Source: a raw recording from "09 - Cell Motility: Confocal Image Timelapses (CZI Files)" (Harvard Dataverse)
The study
Live cells carrying a constitutive red reporter were imaged hourly in hydrogels (3D culture inferred) for cell tracking. Species, cell type and gel composition are not stated. Conditions are Control, Stiff and CondMed (inferred: untreated, stiffened gel, conditioned medium), each with three gels and three fields per gel, in four sessions.

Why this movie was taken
It is one routine recording from the collection, not selected for an event: Control, gel 2, field 3, first session. Both panels show the same 639 µm field (10x/0.30, 1.07 µm/pixel). Left, grey: red reporter, maximum projection of 27 planes (nominal step 5.67 µm), so depth is lost. Right: the same signal in red over brightfield from the middle plane only, used by the authors to track gel drift. There are 11 frames, 1 h apart, labelled hours 2-12; what hour 0 marks is unknown. Contrast is fixed within the movie and the brightest parts saturate. Drift is uncorrected: motion shared by the whole field is gel or stage drift, and cells can brighten or fade by changing depth. Brightfield also shows objects outside the imaged depth; large round outlines are unidentified.

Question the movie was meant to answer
Do the labelled cells change position or shape over 10 h in a control hydrogel, once shared drift is discounted?

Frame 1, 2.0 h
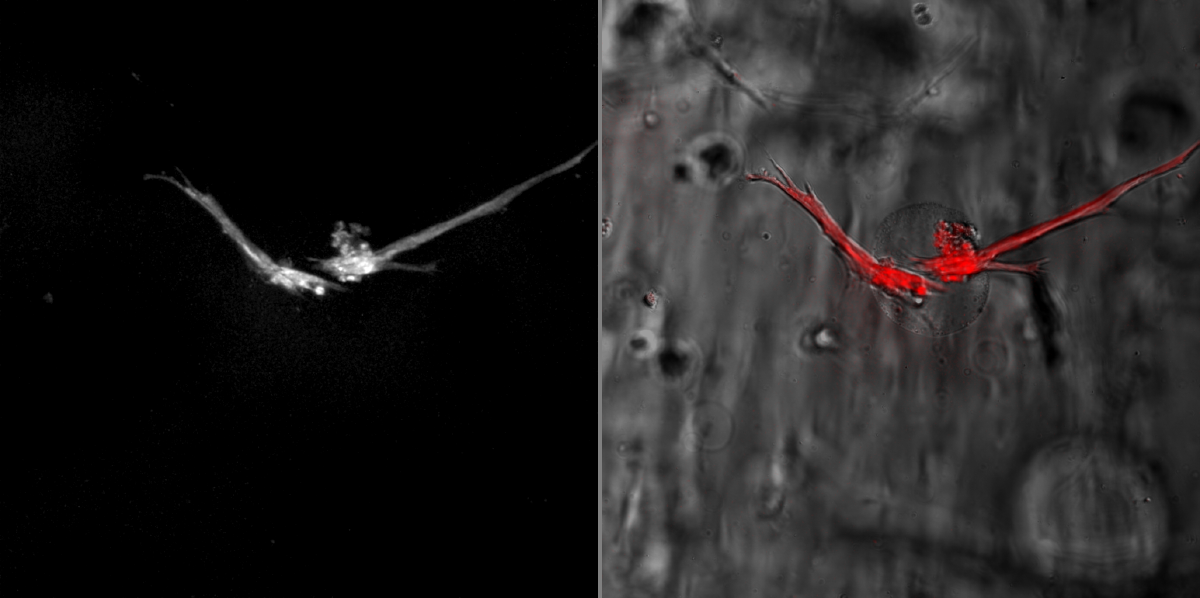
Two strongly elongated cells, or small cell groups, are embedded in an untreated hydrogel, and the hourly series asks whether they move or remodel. A constitutive red reporter marks their bodies and processes, but it does not report signalling or contractility. In other 3D matrices, spindle-shaped cells extend actin-rich protrusions, grip the matrix through adhesions and pull with actomyosin. Advancing also requires the mesh to yield, be degraded or already contain a path, so a cell can probe and pull for hours without moving its body.

At 2 h both are already spread and polarised. Each has a bright, granular body near the other and sends a long process away from it, one about 240 µm in total length, the other over 300 µm and reaching the field edge. The finely split outer tip of the first, and the short forked branch beside the second body, suggest adhesive or exploratory protrusions. The bodies overlap a round, granular-rimmed outline about 125 µm wide; it could be a sphere or a gel cavity that they are anchored to, but projection cannot prove contact. The lobed, clumpy signal above the second body could be blebs, debris or a damaged neighbour. Faint elongated structures elsewhere in brightfield may be cells with little reporter. Motility cannot be judged yet.

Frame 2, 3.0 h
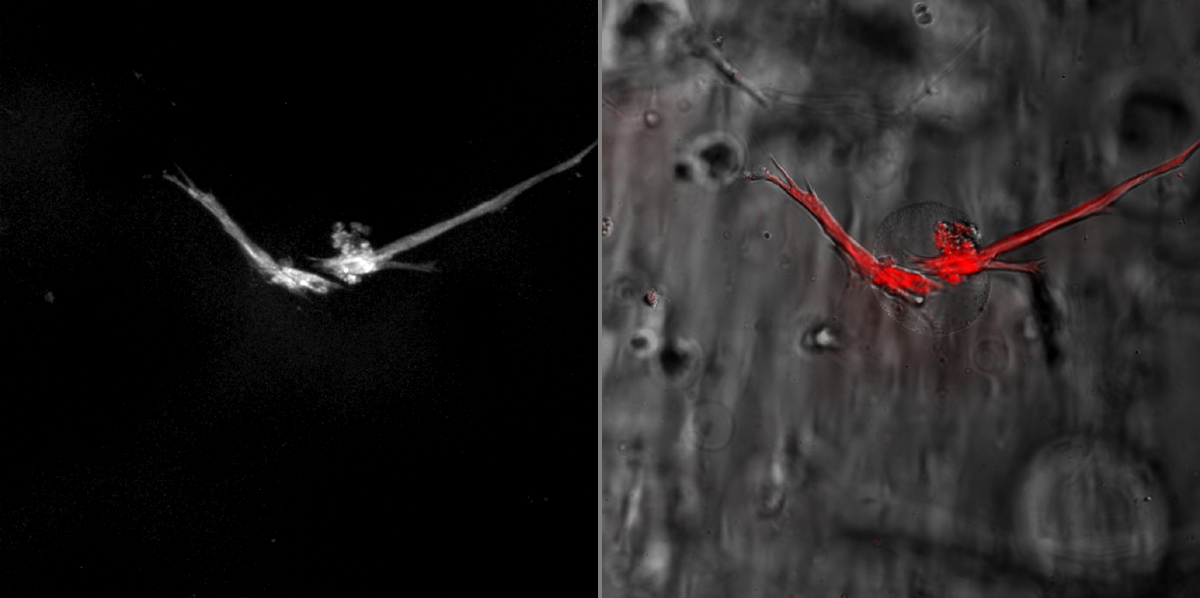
The first cell keeps its distant attachment while reporter thins out in one stretch of the outermost process, and both cells hold their places in the gel. Reporter breaks for roughly 10 µm, yet a faint remnant still marks the original tip and brightfield shows a thin strand running to it. The tip has therefore not withdrawn. The neck behind it may have become too thin to detect, shifted in depth, or lost some cytoplasm to the body while the tip stayed anchored.

Inside the bodies, material is redistributing: the bright clump at the inner end of the first body is gone as a separate spot, and the granular lower edge of the second has rearranged. Vesicle traffic or cortical contraction could do this. The second cell's long process and forked branch stay put, as does the round outline, and shared drift is negligible, so neither body has clearly migrated. The change is local remodelling.

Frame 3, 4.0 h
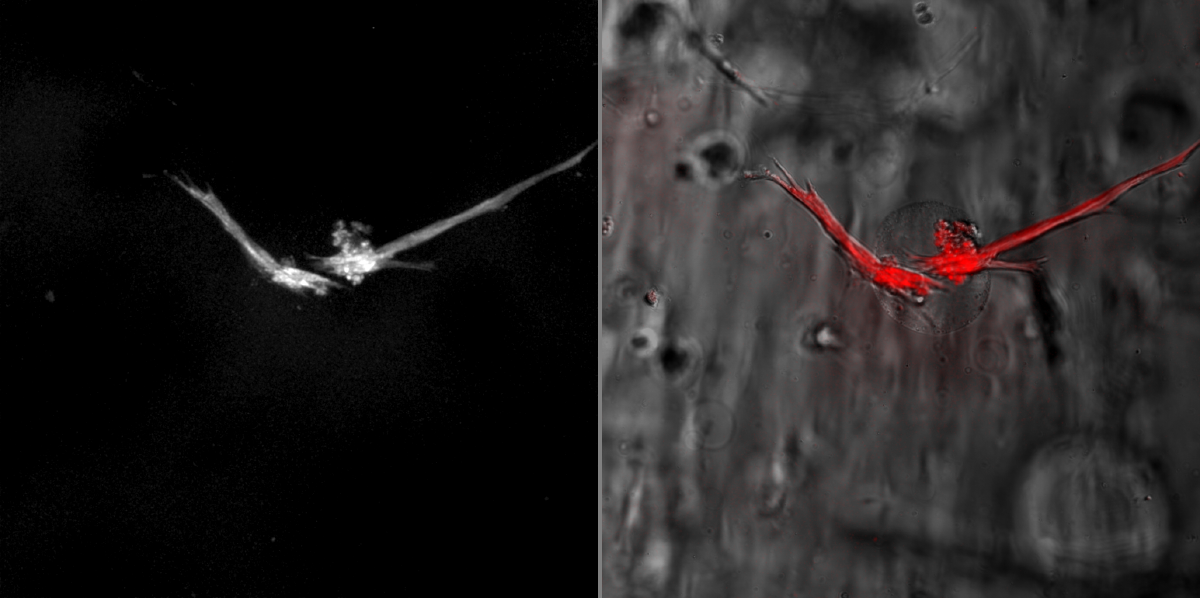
The first cell is still holding its distant attachment: the isolated reporter remnant at the original tip and the dim gap behind it both persist, and brightfield still joins them. A process that is too thin or out of depth explains this as well as cytoplasm flowing back from an anchored tip. Closer to the shaft the cell is adjusting smaller protrusions. Reporter fills a short spike that was already present in brightfield, while it shortens by several micrometres in the straighter side prong beside it.

The second cell's short branch keeps its fork, with reporter fainter in the lower prong, so cytoplasm is unevenly distributed there without a clear change in spread. The lobes on the lower edge of its body have rearranged by several micrometres, probably through cortical or vesicle activity.

Both bodies, the long processes and the lobed clump keep their places relative to the round outline. The cells are remodelling their edges without translocating, which would fit firm adhesion or confinement by the gel, though neither is measured here.

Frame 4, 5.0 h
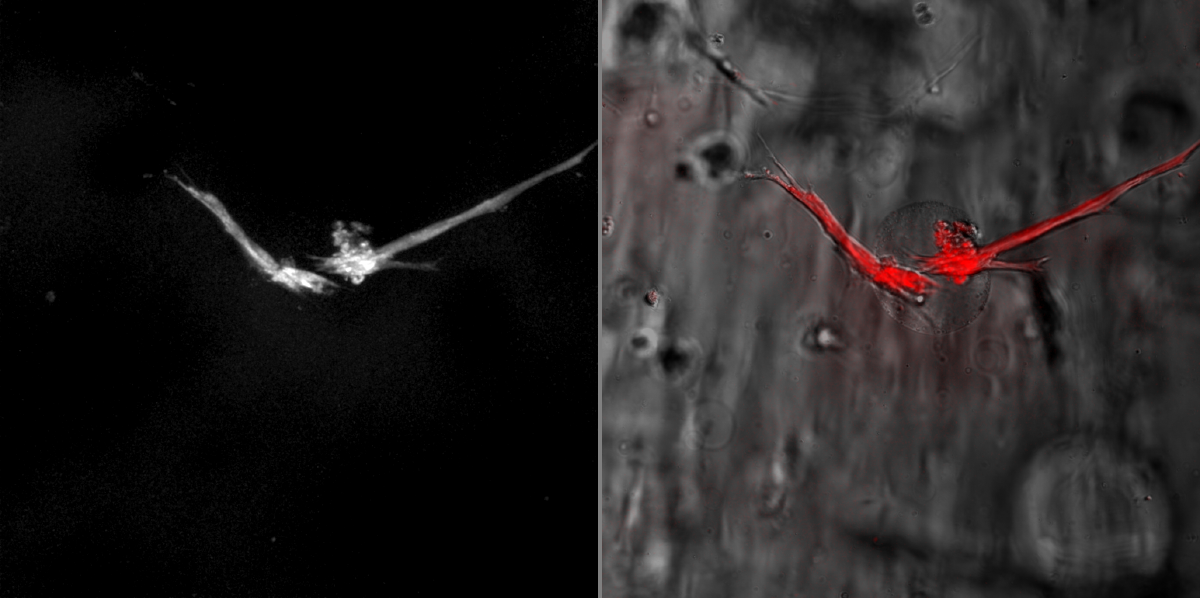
The first cell is remodelling small protrusions at both ends while its body stays put. Its inner taper, which points toward the underside of the second body, has begun to shorten by only about 3 µm, and the finger below it has dimmed and drawn in by a similar amount. At the outer end, the short spike loses its reporter and looks blunter in brightfield. The straight side strand next to it shows more clearly to its full length; its outer half was already faintly visible, so this is probably better contrast or slight thickening rather than new reach. The cell is probably exchanging small contacts at its ends by local actin turnover and contraction.

The second cell carries more reporter in both prongs of its short branch, which keep their spacing, so the fork is refilling rather than splaying. Lobes along its lower edge have rounded and merged. Its shaft and the round outline hold position, so neither cell has translocated.

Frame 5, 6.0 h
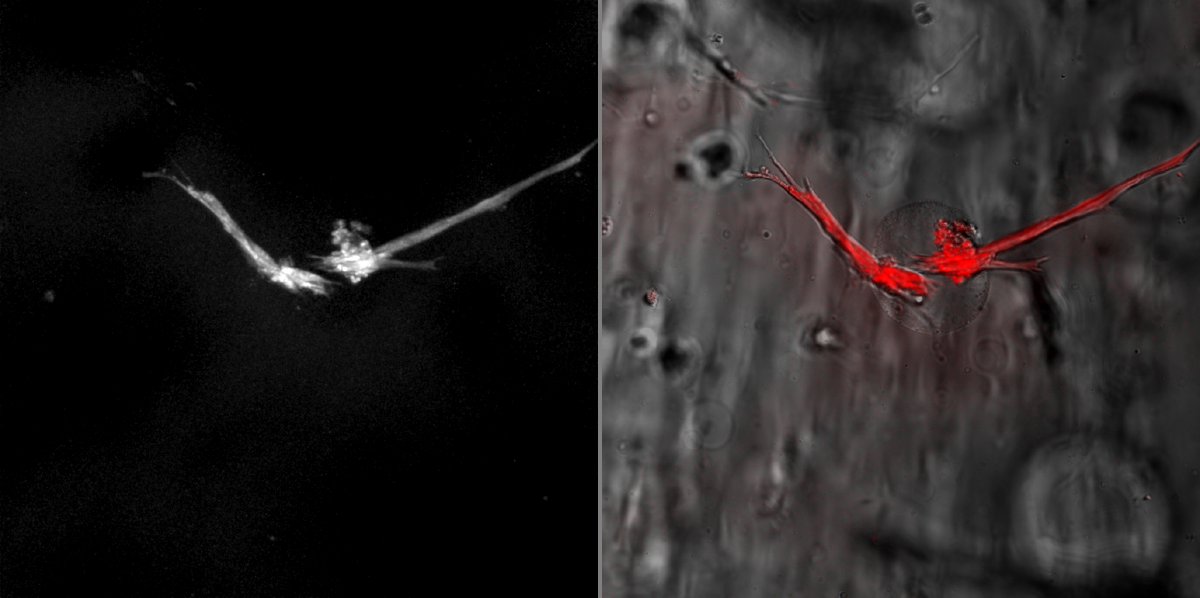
The first cell keeps its outer arbor anchored and is putting more cytoplasm into it. Reporter now runs without a break to the original tip, which has not advanced, so the earlier gap looks more like uneven filling or depth than detachment. The straight side strand ends where it did at 5 h, but its outer half stands out more strongly in brightfield and faint reporter lies along its base. This makes a living protrusion more likely than an emptied retraction fibre, although contrast also changes as a dark, out-of-focus mass above it shifts. Beside it, the short spike has regrown, probably as an actin-based probe.

The cell's inner taper keeps thinning: its end lies about 5 µm further back and frays into faint points facing the second body. This is slow retraction of one fine protrusion, since the body itself does not follow. The second cell's fork keeps its spread and reach, and its shaft holds. Both cells are still remodelling their ends around stationary bodies.

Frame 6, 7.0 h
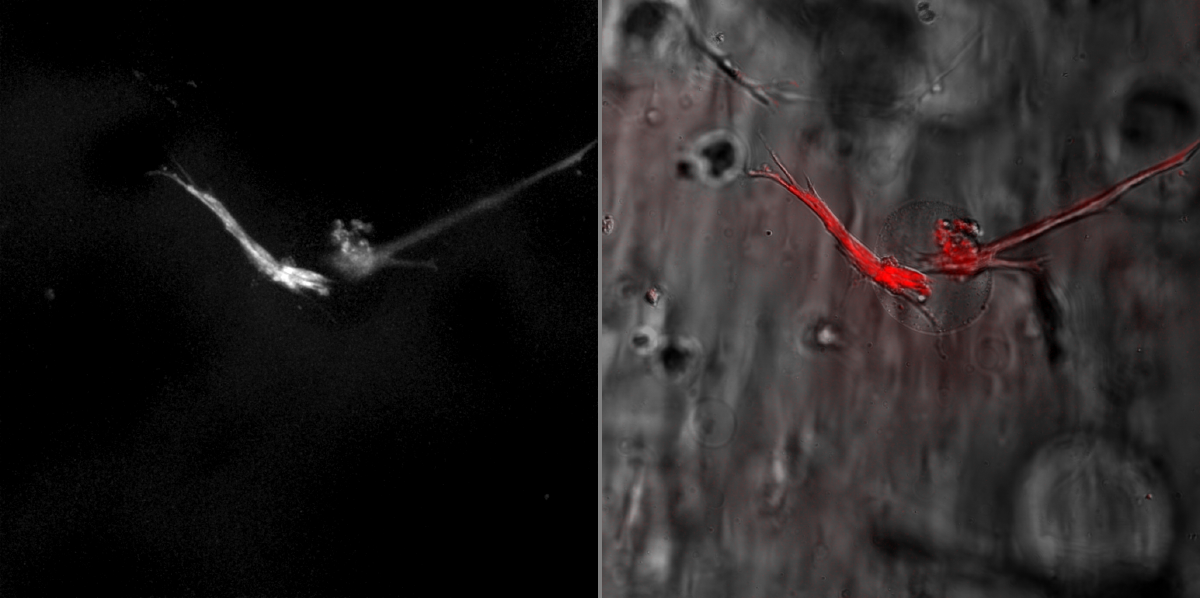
The second cell appears to lose most of its reporter within an hour, the largest change so far, but the pattern points to how the cell is being imaged more than to a loss of its contents. Its body and the nearby shaft fall to roughly a fifth of their earlier signal and blur into a haze, while the far shaft keeps about 60% and stays sharp. Soluble reporter escaping through a ruptured membrane should drain a connected cell more evenly. Brightfield still outlines the shaft and branch in place, and the field's focus has shifted at the same time: a static particle beside the first cell becomes smaller and darker. A depth shift or local optical disturbance is therefore likelier than death, though no viability marker tests this. The lobed clump dims less and keeps its crisp beads, so it may lie at another depth or be a separate compartment.

The first cell's inner taper draws back by another 5 µm or so, leaving blunter fingers. Reporter fades over the last few micrometres of its outer tip, but brightfield shows that tip in place, so it has not withdrawn.

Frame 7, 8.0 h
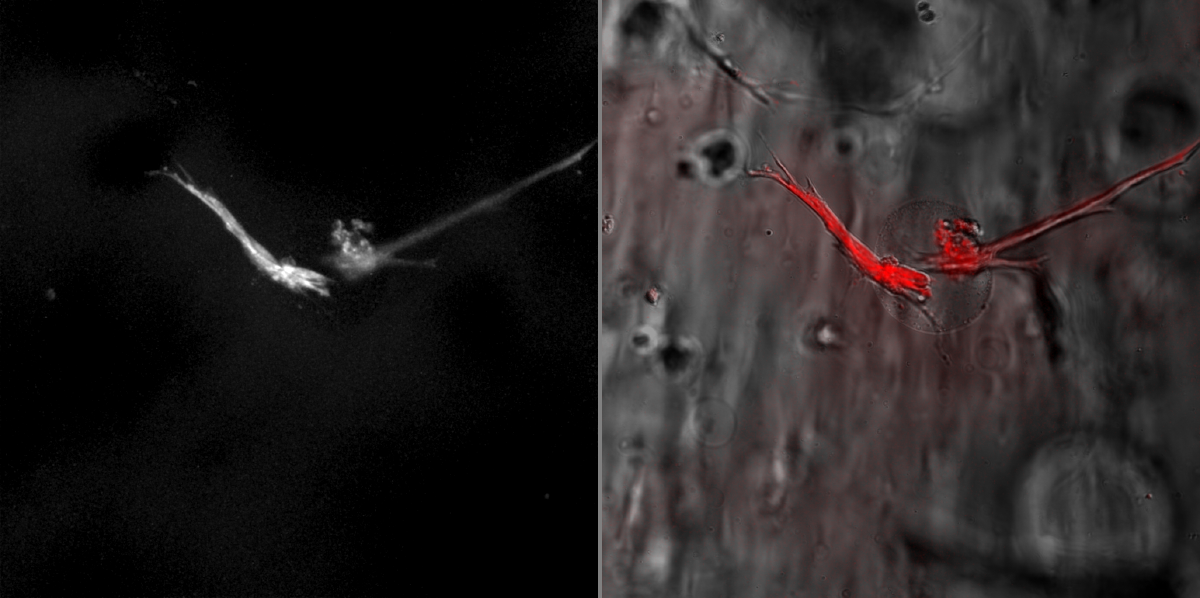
The second cell keeps its anchored outline while its reporter stays dim and hazy, with neither collapse nor clear recovery. The loss is still graded, deepest in the body and near shaft and mild toward the far shaft, and the field's focus remains shifted. A lasting depth or optical change therefore explains this better than one leak; reporter loss from a damaged cell is not excluded. The lobed clump beside it keeps its crisp beads, consistent with a different depth or a separate compartment. Farther along the shaft, brightfield now shows a small side prong separating from it, probably a young protrusion, although the focus shift may have helped reveal it.

The first cell stays bright, with its body and outer arbor in place. Its inner end keeps its blunt fingers and does not extend into the gap, so its neighbour's change has triggered no visible migration.

Above them, a cell-like strand now looks continuous and a round object below it is sharper. Both were faintly visible before, and a dark, out-of-focus mass over them has shrunk toward one side, so this is better viewing rather than a cell extending. The same mass blocks fluorescence, so the strand's reporter content cannot be judged.

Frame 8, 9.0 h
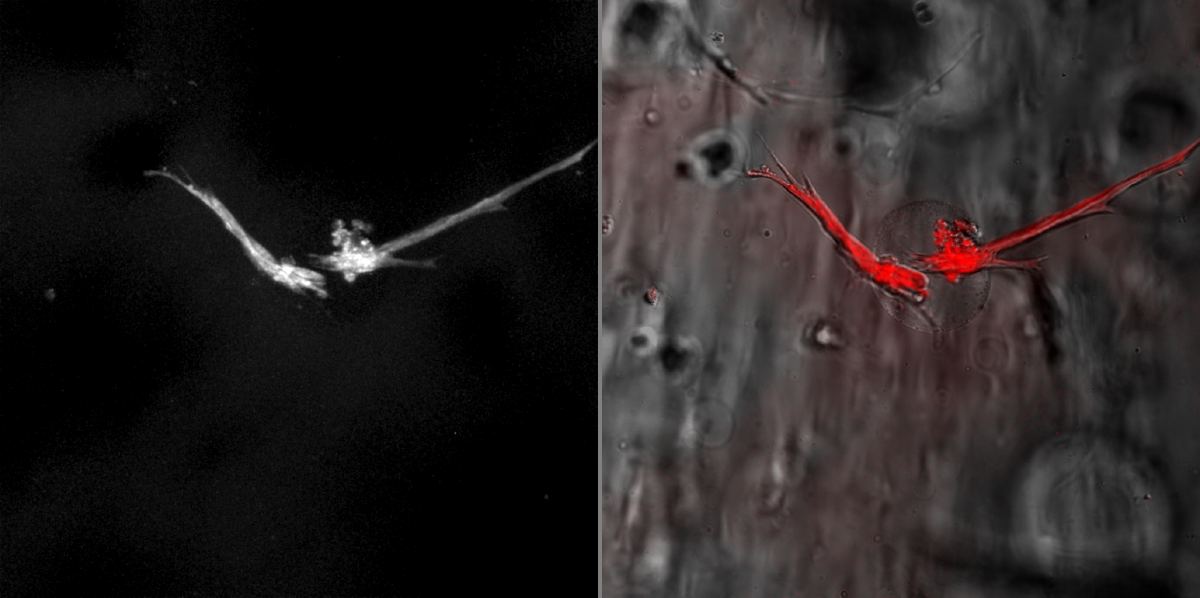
The second cell's reporter returns to its body and shaft within an hour, so it had kept its contents through the dim period. A lysed cell could not refill this way, and resealing followed by new synthesis and maturation of reporter would probably be too slow. The granules and streaks return in much the same arrangement as before the dimming, as the field's focus returns to its earlier state. A temporary change in depth or light path therefore fits best, although its exact cause is unproven. The short branch recovers less completely than the body, so some cytoplasm may have left it.

The points facing the first cell refill along strands that brightfield already showed at 8 h, so they are not new growth toward it. The small side prong on the long shaft now carries reporter and is separate from the shaft in both channels, which makes it a real protrusion. The first cell stays as bright as before, and its blunt inner fingers look slightly more compact, with its last faint wisp gone. Both bodies hold position relative to the round outline, so neither cell has migrated.

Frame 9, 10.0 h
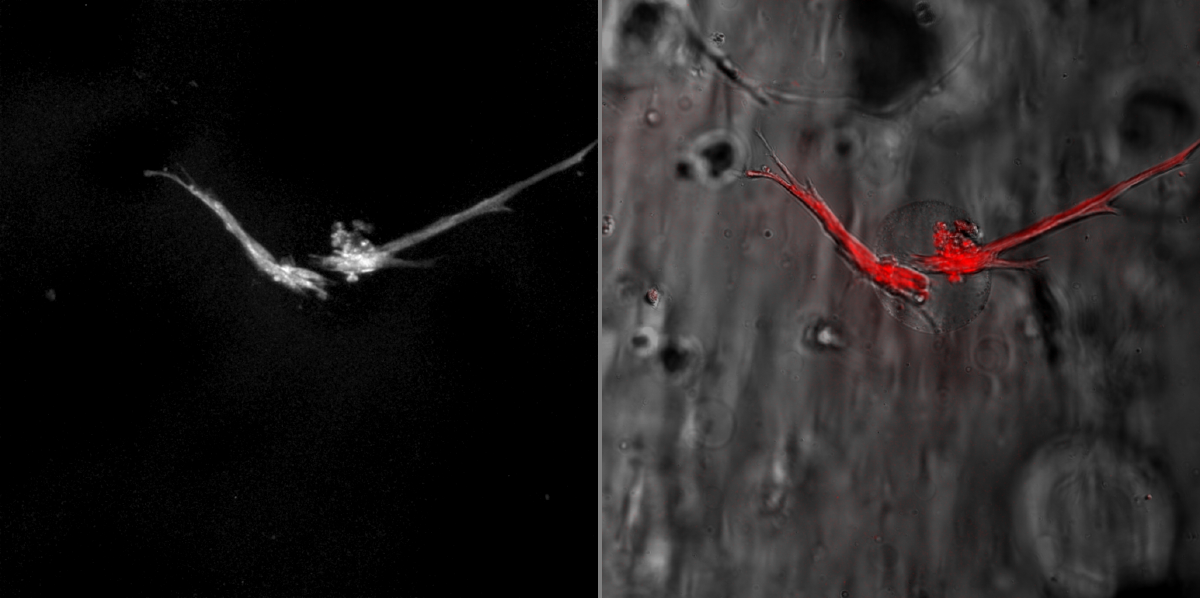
Both cells spend this hour anchored in the gel, with no directed movement of their bodies, while two fine protrusions grow. On the second cell's long shaft, the side prong near the field edge reaches about 5 µm farther and fills with reporter. On the first cell, the outer half of the straight side strand thickens in brightfield and its tip lies about 5 µm farther out. Both are probably local actin-driven extensions, although a small tilt in depth could contribute.

The second cell keeps its reporter in the body and shaft, so its recovery is sustained. Its short branch stays dimmer while holding its reach. The lobe beneath its body begins to divide into smaller lobes, probably through local cortical or vesicle rearrangement. The first cell's inner end stays blunt and does not cross the gap. Cells and background dim together this hour, which reflects imaging rather than loss of reporter. Growth of fine processes around stationary bodies fits lasting adhesion or gel confinement, though neither is measured.

The unidentified strand above has not extended; it stays continuous along the edge of the dark mass.

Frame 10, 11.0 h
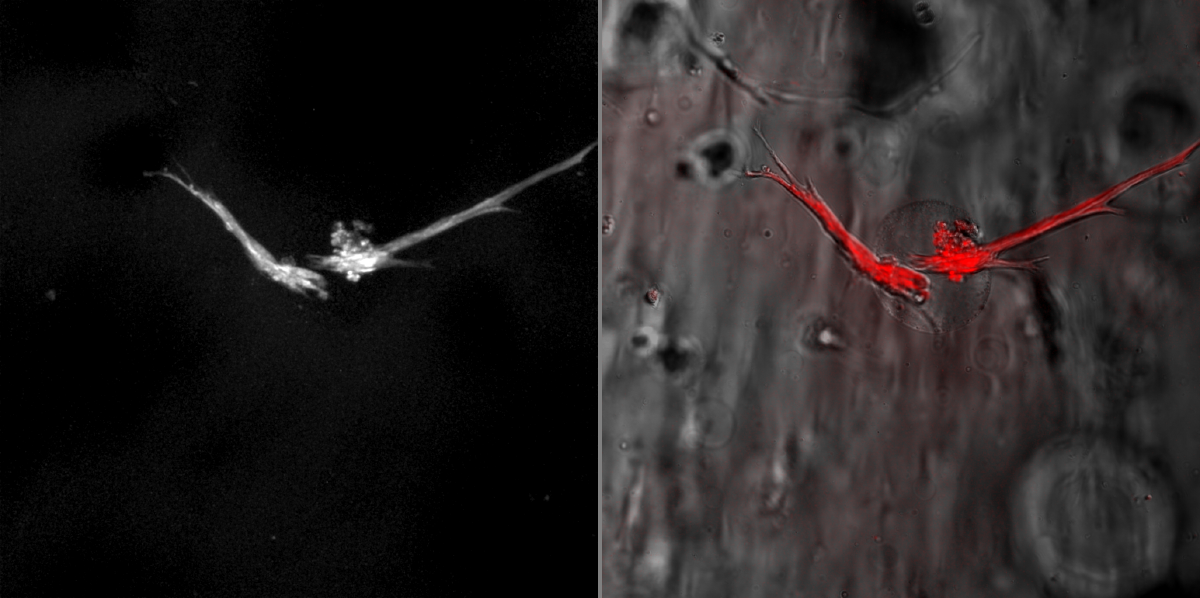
The cells are still extending small protrusions while their bodies stay anchored. On the second cell's long shaft, the fine side prong near the field edge reaches a further 6-7 µm outward, in both reporter and brightfield, while the shaft beside it holds position. This is probably continued actin-driven extension, although a prong tilting into focus could look similar. At the other end of that cell, the lobe beneath the body has split into a small cluster, continuing its earlier blebbing-like or vesicular rearrangement. The short branch keeps its reach in brightfield but holds clearly less reporter than in the first hours, so cytoplasm may be leaving it or the branch may be thinning.

The first cell's inner end loses only a faint wisp from its upper finger, whose blunt edge stays where it was, and the lower finger is fixed. Its straight side strand stays thick and prominent to the tip. None of these changes moves the body. Cells and background brighten together across the field, so the rise in background is not evidence that these cells released reporter.

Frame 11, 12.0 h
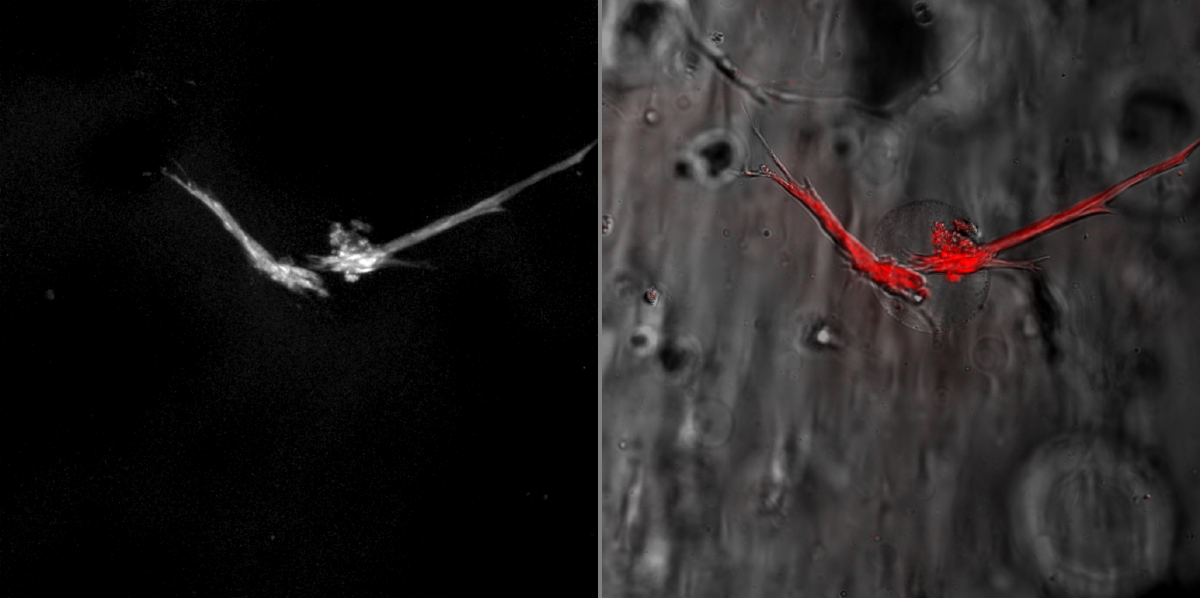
The cells end the recording as they began, anchored and probing at their edges without moving their bodies. The second cell withdraws the side prong on its long shaft by roughly 10 µm, while the shaft beside it holds; a short prong remains, so the advance was mostly transient. The lobes beneath its body gather into a more compact cluster. The first cell's two inner fingers lie closer together, with the upper one slightly shorter.

The first cell's outermost reporter breaks up and fades, yet brightfield still shows the tip in place, with a remnant of reporter, so as at 3 h uneven filling or depth explains this better than detachment. Its straight side strand instead looks thicker, and a fine thread now runs roughly 25 µm beyond its tip in brightfield. This could be a filopodium-like extension, or an existing thread coming into focus.

Over 10 h, both cells reshape fine protrusions by about 5-20 µm, while neither body is displaced by more than about 1 µm relative to the gel and the round outline. Firm adhesion, balanced pulling or a mesh that resists passage could each hold them; this movie cannot separate these causes.

